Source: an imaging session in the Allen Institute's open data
# Five somatostatin cells in visual cortex answer the second flash twice as strongly as the first

The mouse in this session earned water by noticing when a repeating picture changed. Five inhibitory neurons in its primary visual cortex responded only weakly at just that moment. The first flash of a picture they preferred drew a small response. The second flash, three quarters of a second later, drew twice as much, and the third a little more. One missing flash was enough to set their calcium signals back.

The mouse then supplied an experiment of its own. It stopped working after 25 minutes and sat through 35 more minutes of the same pictures. The cells' responses now rose and fell fourfold with the pupil, and four of the five ended up with a different favourite picture. The doubling from first flash to second stayed as it was. It looks like a standing property of these cells or their circuit, present whether or not the animal is performing the task.

## The cells and the experiment

Somatostatin-expressing (Sst) interneurons collect excitation from nearby pyramidal cells and send inhibition back, largely to their dendrites. The excitatory synapses they receive facilitate, meaning that they strengthen during a train of spikes, so the inhibition arrives with a delay (Stachniak and colleagues, Journal of Neuroscience, 2023). Sst cells and a second class of interneuron, the VIP cells, inhibit each other.

Seven Sst cells, called A to G here, were imaged with the calcium indicator GCaMP6f in a five-month-old male mouse. They lay 275 micrometres deep, about the lower part of layer 2/3. Eight natural pictures were used, each flashed for 250 milliseconds every 750 milliseconds and repeated until another took its place. A lick within 750 milliseconds of a change earned water. There were 275 changes, five of them rewarded for free, and 185 flashes were omitted without warning. The pictures were not those of the mouse's original training, but it had seen them in five earlier sessions. A grey screen came before and after the task, and a short film, shown ten times, came last.

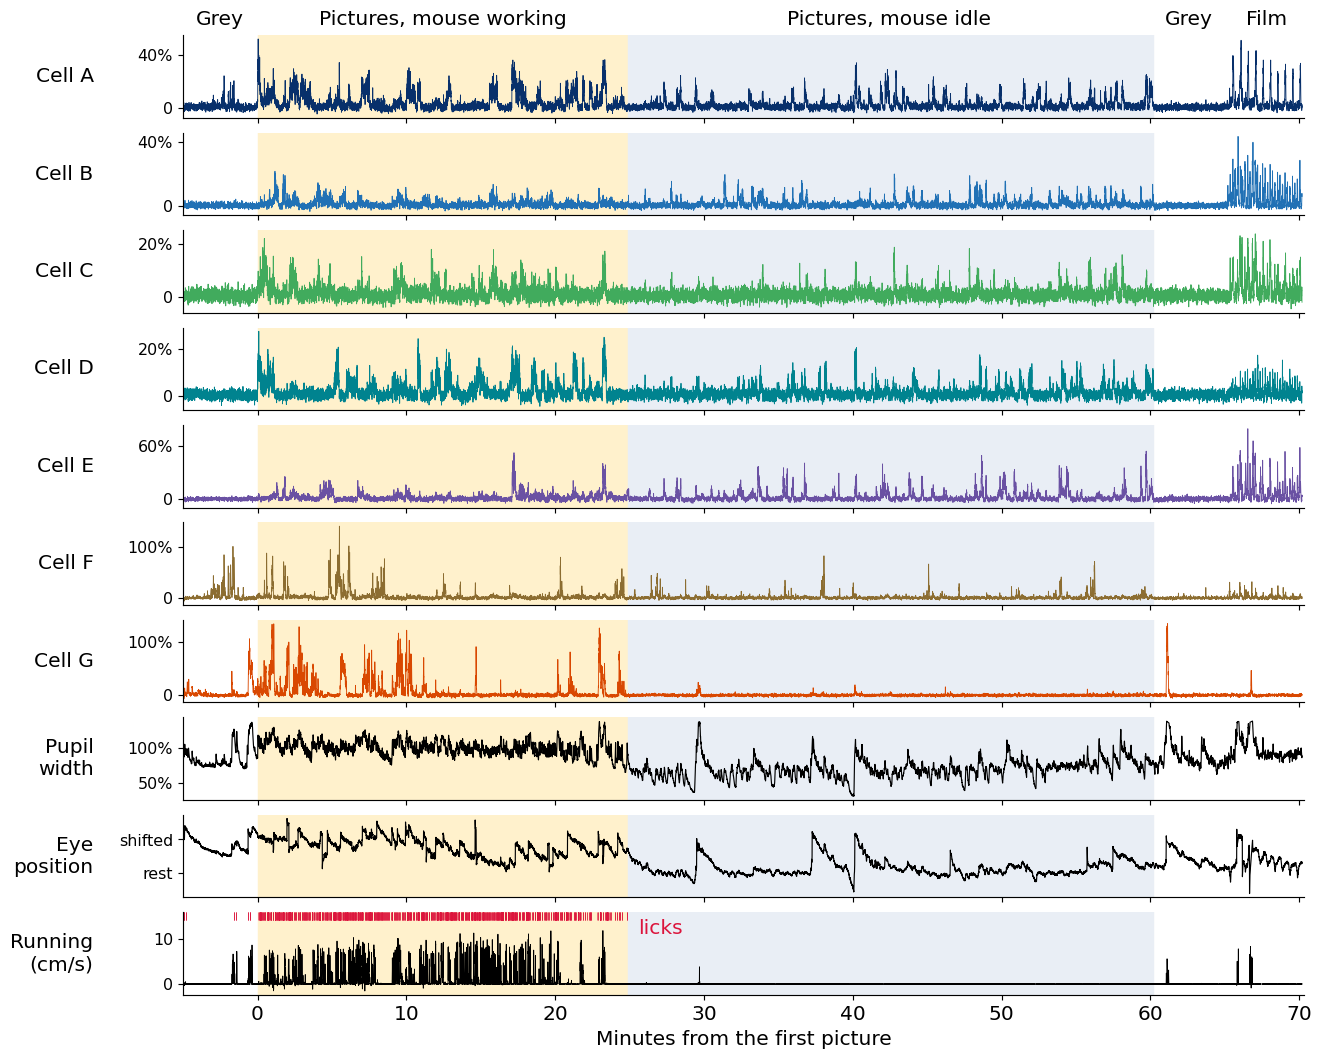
The figure shows the whole session, with each cell's activity as a percentage rise in fluorescence. While working, the mouse licked in bouts about every five seconds and caught 32 of 59 changes. Much of this was guessing. After at least three seconds without a lick, it began licking on 49% of changes, but also on 27% of plain repeats. Once idle, it ignored all 211 changes and almost never ran. Its pupil shrank to 70% of its working width, and its eye settled into a different position.

Below, a response means the fluorescence a flash adds beyond what is left from the previous flash. A cell's preferred pictures are those that draw more than 40% of its best response. The recording has a large background signal, so ratios are more meaningful than absolute percentages.

## 1. Five cells are selective and slow to rise

Cells A to E were nearly silent on the grey screen and followed the flashes. Each preferred two to five of the eight pictures, with best responses of 3 to 12%, and each had its own set. They also responded to particular moments of the film, with correlations between showings of 0.36 to 0.82, against at most 0.15 by chance. In four of them the film drove peaks two to five times higher than the best picture did.

Their fluorescence reached half its peak between 125 milliseconds (cell A) and 182 milliseconds (cell E) after flash onset. It peaked at 275 to 300 milliseconds, just after the picture had gone. These times include the lag of the indicator. Timing depended as much on the picture as on the cell: cell E took 144 milliseconds for one picture and 206 for another that drove it about equally.

These cells therefore do more than report the overall level of local activity. Each probably samples a different group of pyramidal cells, and inherits both its preferences and its timing from them.

## 2. The response doubles on the second flash

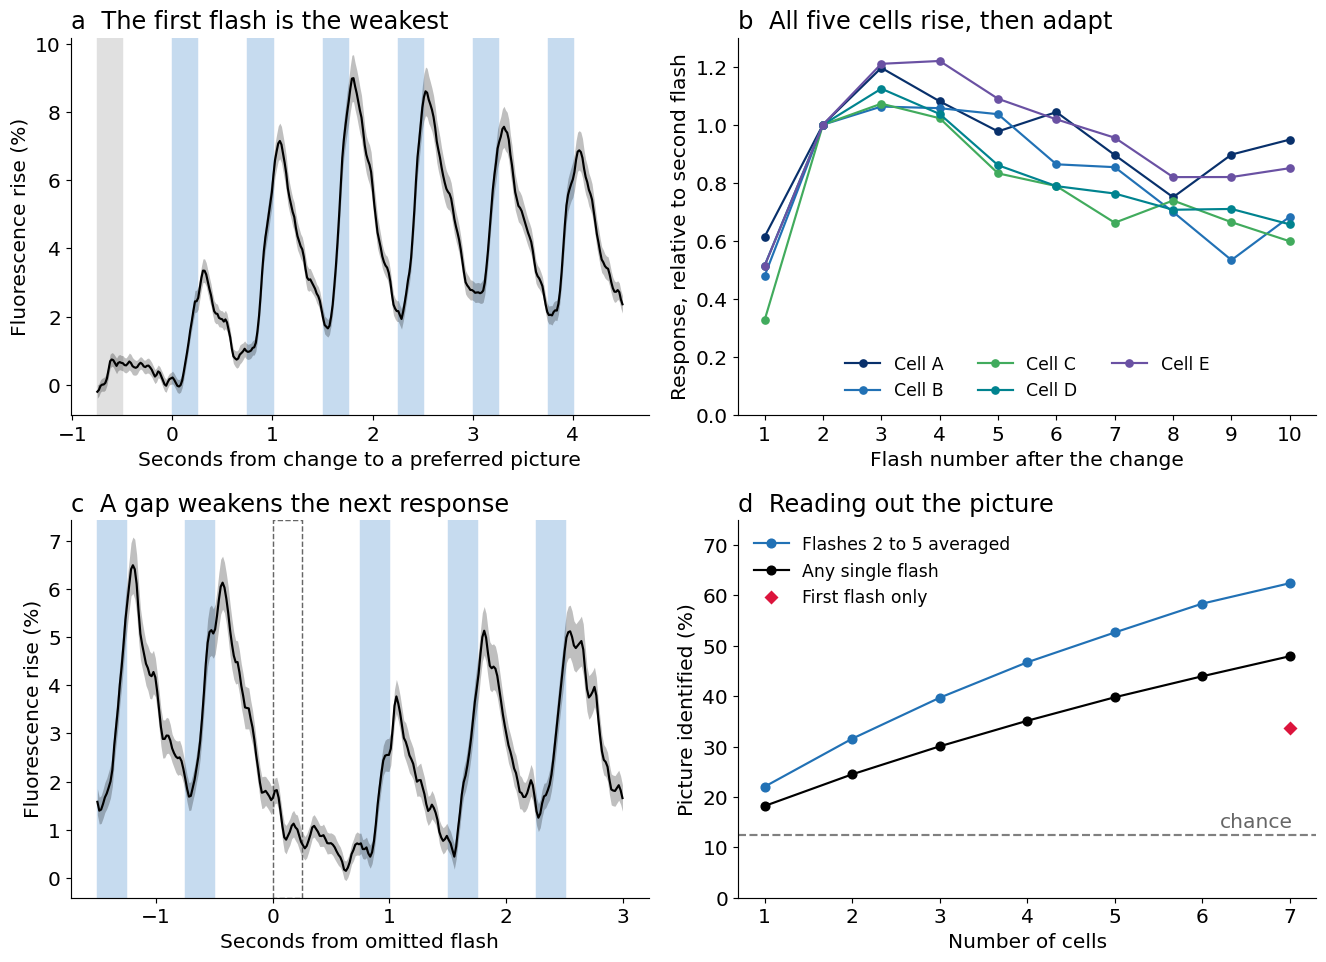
Across 182 changes to a preferred picture, the mean response was 2.4% on the first flash, 5.1% on the second and 5.6% on the third (panel a shows the changes that came from a non-preferred picture). The second was 2.1 times the first, with a 95% interval of 1.9 to 2.4, and it was the larger on 78% of changes. Every one of the five cells did this, by factors of 1.7 to 3.2 (panel b). Ordinary adaptation then took over, and by the tenth flash the response had fallen to 64% of the third.

A change gave these five cells no immediate push. Averaged over all pictures, the first flash of a new picture drew 0.92 times as much as the last flash of the old one. The cells' strongest activity came one to three seconds later, after the time allowed for the mouse's answer had run out.

Behaviour made no detectable difference. The ratio was 2.2 while the mouse worked and 2.0 while it was idle. It was 2.3 on changes that the working mouse caught and 2.2 on those it missed. In the idle mouse there was no licking or reward, and the pupil did not widen between the two flashes. Nor does the effect come from choosing preferred pictures, since with all eight included the ratio was 1.8.

The most serious rival is the indicator itself, which brightens disproportionately when calcium is already raised. Changes from one preferred picture to another test this, because the cells as a group then enter the first and second flashes at about the same fluorescence (1.5% and 1.6%). The second response was still 1.8 times the first. When the old picture had been driving the cell especially hard, the ratio was 1.5. Leftover calcium may thus contribute, and could account for most of the effect in cell A, but not in the other four. Much of the enhancement is specific to the picture and has to be built again for each new one. Twice the fluorescence need not mean twice the spikes, however.

The labelled Sst fibres between the cell bodies behaved differently. Their faint signal did respond to the change, with the first flash of a new picture drawing 1.5 times as much as the last flash of the old one. Over all pictures it then grew only 1.1 times from the first flash to the second. That rules out the surrounding tissue as the source of the doubling. It also suggests that other Sst cells answer a change promptly, or that the cell body lags behind its own fibres and magnifies a modest increase in input.

Facilitating synapses are a natural candidate mechanism. A new picture recruits a new set of pyramidal cells, whose synapses onto the Sst cell have not yet been primed. But facilitation is usually measured over tens of milliseconds, and here it would have to survive a half-second blank. Alternatively, the change may briefly recruit inhibition of Sst cells, perhaps from VIP cells. This session cannot separate the two.

## 3. One missing flash weakens the next calcium response

None of the five cells responded to an omitted flash. Their fluorescence simply decayed (panel c). The gap showed its effect on the next flash. Over 103 omissions of a preferred picture, the returning picture drew only 59% of the response before the gap, with an interval of 48 to 72%. Comparable stretches without an omission retained 95%. All five cells dipped, to between 52 and 70%, and one flash later the group was back to 87%.

A cell that was merely fatigued should respond more after a rest. These cells responded less, and the response after a gap (2.6%) was close to the response to a new picture (2.4%). The simplest account is a trace of the last flash that survives 0.5 seconds of grey but has largely faded after 1.25 seconds. Here that trace could be the cell's own calcium acting on the indicator. Flashes after a gap drew about 90% as much as ordinary flashes that began from equally low fluorescence, so it is uncertain whether firing dips as well.

Other work offers a second account. In this task VIP cells ramp up when a familiar picture is omitted, though hardly at all for novel pictures (Garrett and colleagues, eLife, 2020). If five earlier sessions had made these pictures familiar, VIP cells could be inhibiting Sst cells just as the picture returns.

## 4. Response size follows the pupil more than the task

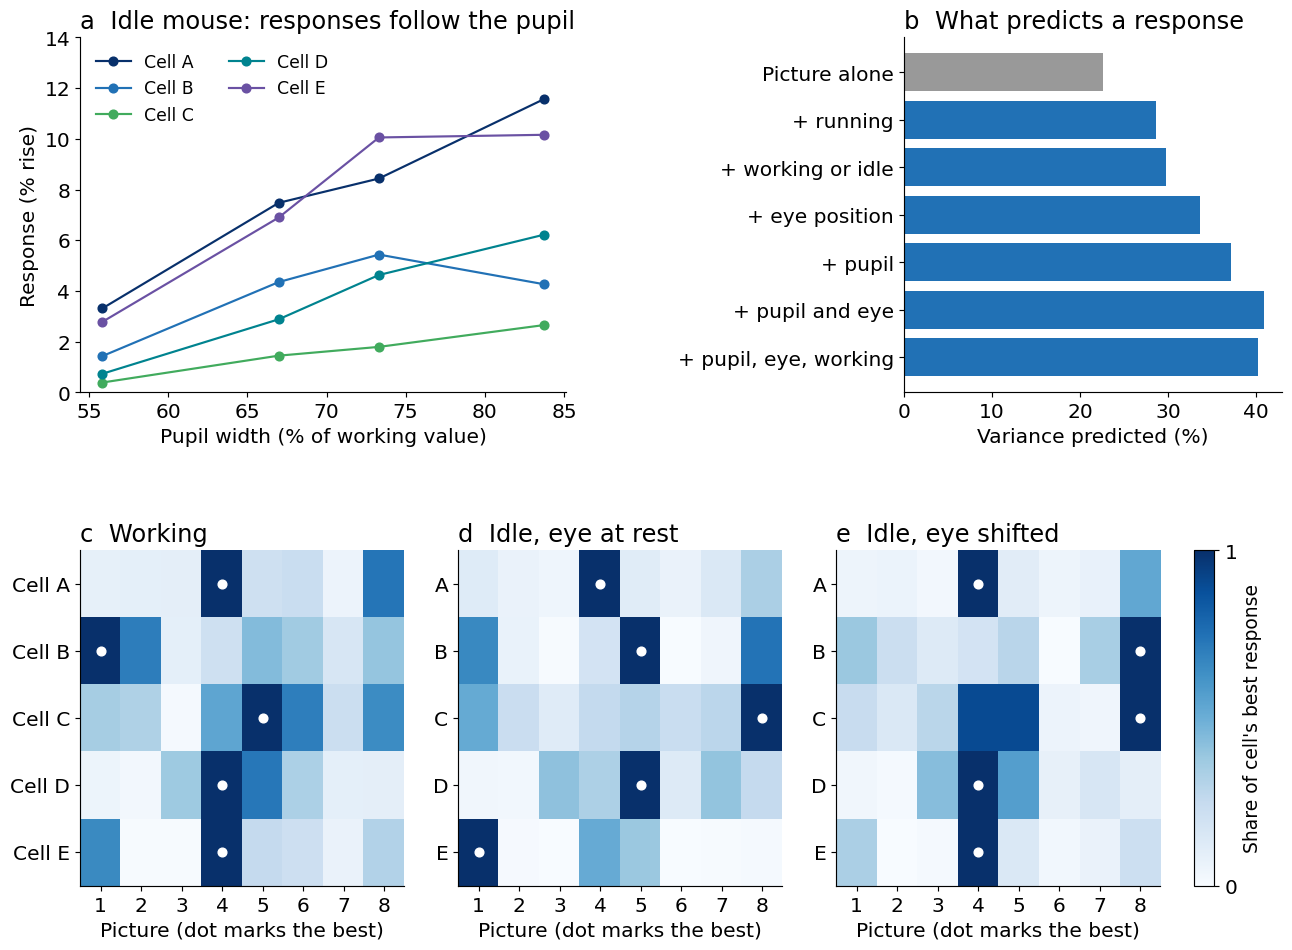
When the mouse quit, the five cells' mean response over all pictures fell by 38%, nearly all of the loss being in cells A, C and D. That average hides large swings within the idle period. With the pupil in the narrowest quarter of its idle range, preferred pictures drew 1.7%. In the widest quarter they drew 7.0%, as much as the 6.8% seen during work. Individual cells grew by factors of 3 to 8 (panel a). The mouse was neither running nor licking, and the relation weakened but remained after allowing for elapsed time, eye position and eyelid opening.

Picture identity alone predicted 23% of the flash-to-flash variance in held-out responses (panel b). Knowing whether the mouse was working raised this to 30%. Knowing pupil size instead raised it to 37%, and pupil with eye position to 41%. Beyond those two, neither working, running nor elapsed time added as much as one percentage point.

On the grey screen the same cells barely followed the pupil, with correlations no higher than 0.19. A wide pupil thus went with stronger visual responses without activating the cells by itself. Running is known to act similarly, raising Sst activity during visual stimulation but hardly at all in darkness (Pakan and colleagues, eLife, 2016). Arousal probably strengthens the pyramidal drive, or makes Sst cells more sensitive to it. Part of the effect could be optical, since the wide pupil admitted a little over twice as much light as the narrow one.

## 5. Favourite pictures shift within the hour

The responses changed in pattern as well as size. Four of the five cells had a different best picture in the idle mouse than in the working one (panels c and d), though the best often led only narrowly. Cell D's response to picture 4 fell from about 12% to 3%, while cell E's response to picture 1 rose from about 5% to 11%. In these four cells the working and idle preferences correlated at 0.57 to 0.77, each lower than sampling noise would explain. Cell A kept its preferences throughout.

Quitting was not the only turning point. Preferences were steady between the two halves of the idle period, correlating at 0.82 to 0.98, but some had already moved during work. Cell E favoured picture 1 in the first half of the working period and picture 4 in the second, and the two halves correlated at only about 0.3. Cell B had largely taken on its idle preferences before the mouse stopped.

The change would matter to anything reading these cells. A readout fitted to the working mouse identified the picture on about a third of idle flashes, whereas one fitted to the idle mouse identified half.

It would be tempting to conclude that the task retunes inhibition. But on eight occasions the idle mouse's eye shifted back towards its working position, usually with a widening of the pupil. During those episodes cells D and E returned to their average working preferences, with correlations of 0.97 and 0.95 (panel e), although cell D's recovery rests on a single run of ten flashes. Their working preferences can thus appear without the task. Cell C recovered only partly and cell B not at all.

A plausible cause is that moving the eye puts a different part of each picture on a cell's receptive field. This is unproven. The episodes were few, eye position and arousal moved together, and the picture-by-picture effects of eye position during work did not match those during idleness (correlation 0.06). Cell E even held its idle favourite early in the work, when the eye was furthest from rest.

## 6. The cells fluctuate together, yet a handful can identify the picture

On repeats of the same picture, cells A to E tended to be strong or weak together. These fluctuations correlated at 0.25 on average, equally in the working and the idle mouse. Allowing for pupil, eye position and running left 0.18. Pairs correlated at 0.39 when the picture drove both cells, at 0.12 when it drove neither, and at zero during omissions. Even the most distant pair, nearly 300 micrometres apart, reached 0.53 for a picture both preferred. This pattern fits a common gain acting on separately tuned inputs, though measurement noise would also hide any correlation between nearly silent cells. Cells F and G stood largely outside the group.

From a single held-out flash, one cell identified the picture 18% of the time on average, against 12.5% by chance. Three cells reached 30%, the best three 42%, and all seven 48%, with no plateau in sight (panel d of the second figure). Averaging the second to fifth flashes gave 62%. Removing the shared fluctuations hardly helped, so at this group size they cost little.

Accuracy was only 34% on the first flash of a picture, against 48% on the second. The cells thus said least about the picture when the mouse had to decide. Their summed first response also did not distinguish 32 caught changes from 27 missed ones, although so few trials could reveal only a large effect.

## 7. Two cells follow other rules

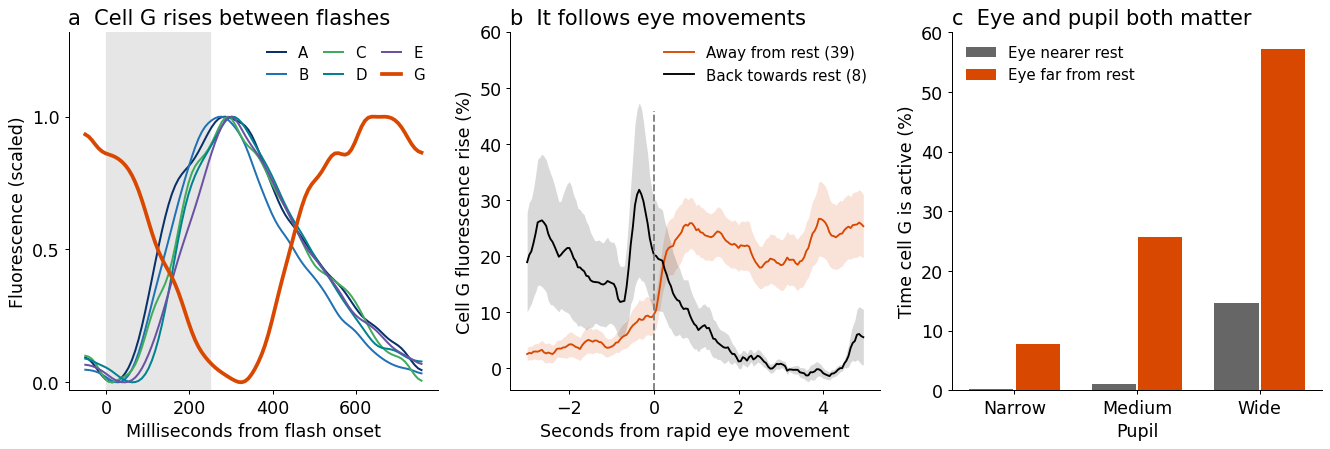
Cell G produced some of the largest signals of the session, rising by more than 130%, and it ran opposite to its neighbours. When active, it dipped with each flash and recovered in the blank, reaching its low at about 340 milliseconds and its high at about 620 (panel a). It could be intensely active on the plain grey screen, and it had no repeatable response to the film. It was active, meaning more than 10% above rest, for 22% of the working period and 0.4% of the idle period. The decline began early, from 35% in the first half of the work to 8% in the second.

This looks like an engagement signal, but the cell was closely tied to the eye. Its activity rose after 36 of 39 rapid eye movements away from the resting position, substantially after about two thirds of them. On average it went from 6% to 23% and stayed up for seconds (panel b). The pupil nearly always widened too, but similar widenings without an eye movement brought only a third of that rise. After the eight movements in the opposite direction activity fell from 19% to 5%, mostly on two occasions, although the pupil stayed wide. With a wide pupil, the cell was active 57% of the time when the eye was far from rest and 15% when it was nearer (panel c). Running was not required, and the activity was unrelated to sideways movement of the tissue.

The picture mattered as well. In the working mouse, cell G was active 42% of the time while picture 2, 6 or 8 was repeating, and 8% of the time during the other five. The difference remained after allowing for pupil and eye position.

Cell G may receive a signal about eye position or orienting, combined with arousal. A plainer guess is that its receptive field meets a fixed feature, such as the edge of the screen, only when the eye is turned. Its dips could reflect inhibition recruited by each picture, and more strongly by some than by others. Receptive fields were not mapped, so these remain guesses.

Cell F gave sparse, large bursts, including on the grey screen. When pictures drove it, it took about 300 milliseconds to reach half its peak, roughly twice as long as the main group. It overlaps cell A in the image, and their signals are slightly mixed. Their large events and preferences differ, however, so they appear to be two cells.

## What this suggests about the circuit

In this one mouse, the five flash-driven Sst cells responded most to a flash when a preferred picture had just been shown, was now shown again, and the pupil was wide. If their output follows their calcium, their targets receive relatively little inhibition from them when such a picture is new, and more once it repeats. This need not hold for Sst inhibition as a whole, since the surrounding fibres responded more to a new picture than to the old one.

In auditory cortex, silencing Sst cells increases responses to frequent tones but not to rare ones, although the Sst cells there themselves fire more to the rare tones (Natan and colleagues, eLife, 2015). The five cells here might help a change stand out by holding back while it happens. That role is a hypothesis, since no pyramidal cells were recorded and nothing was manipulated. What the session does show is that the first flash stayed weak for more than half an hour after the mouse had stopped responding to it.

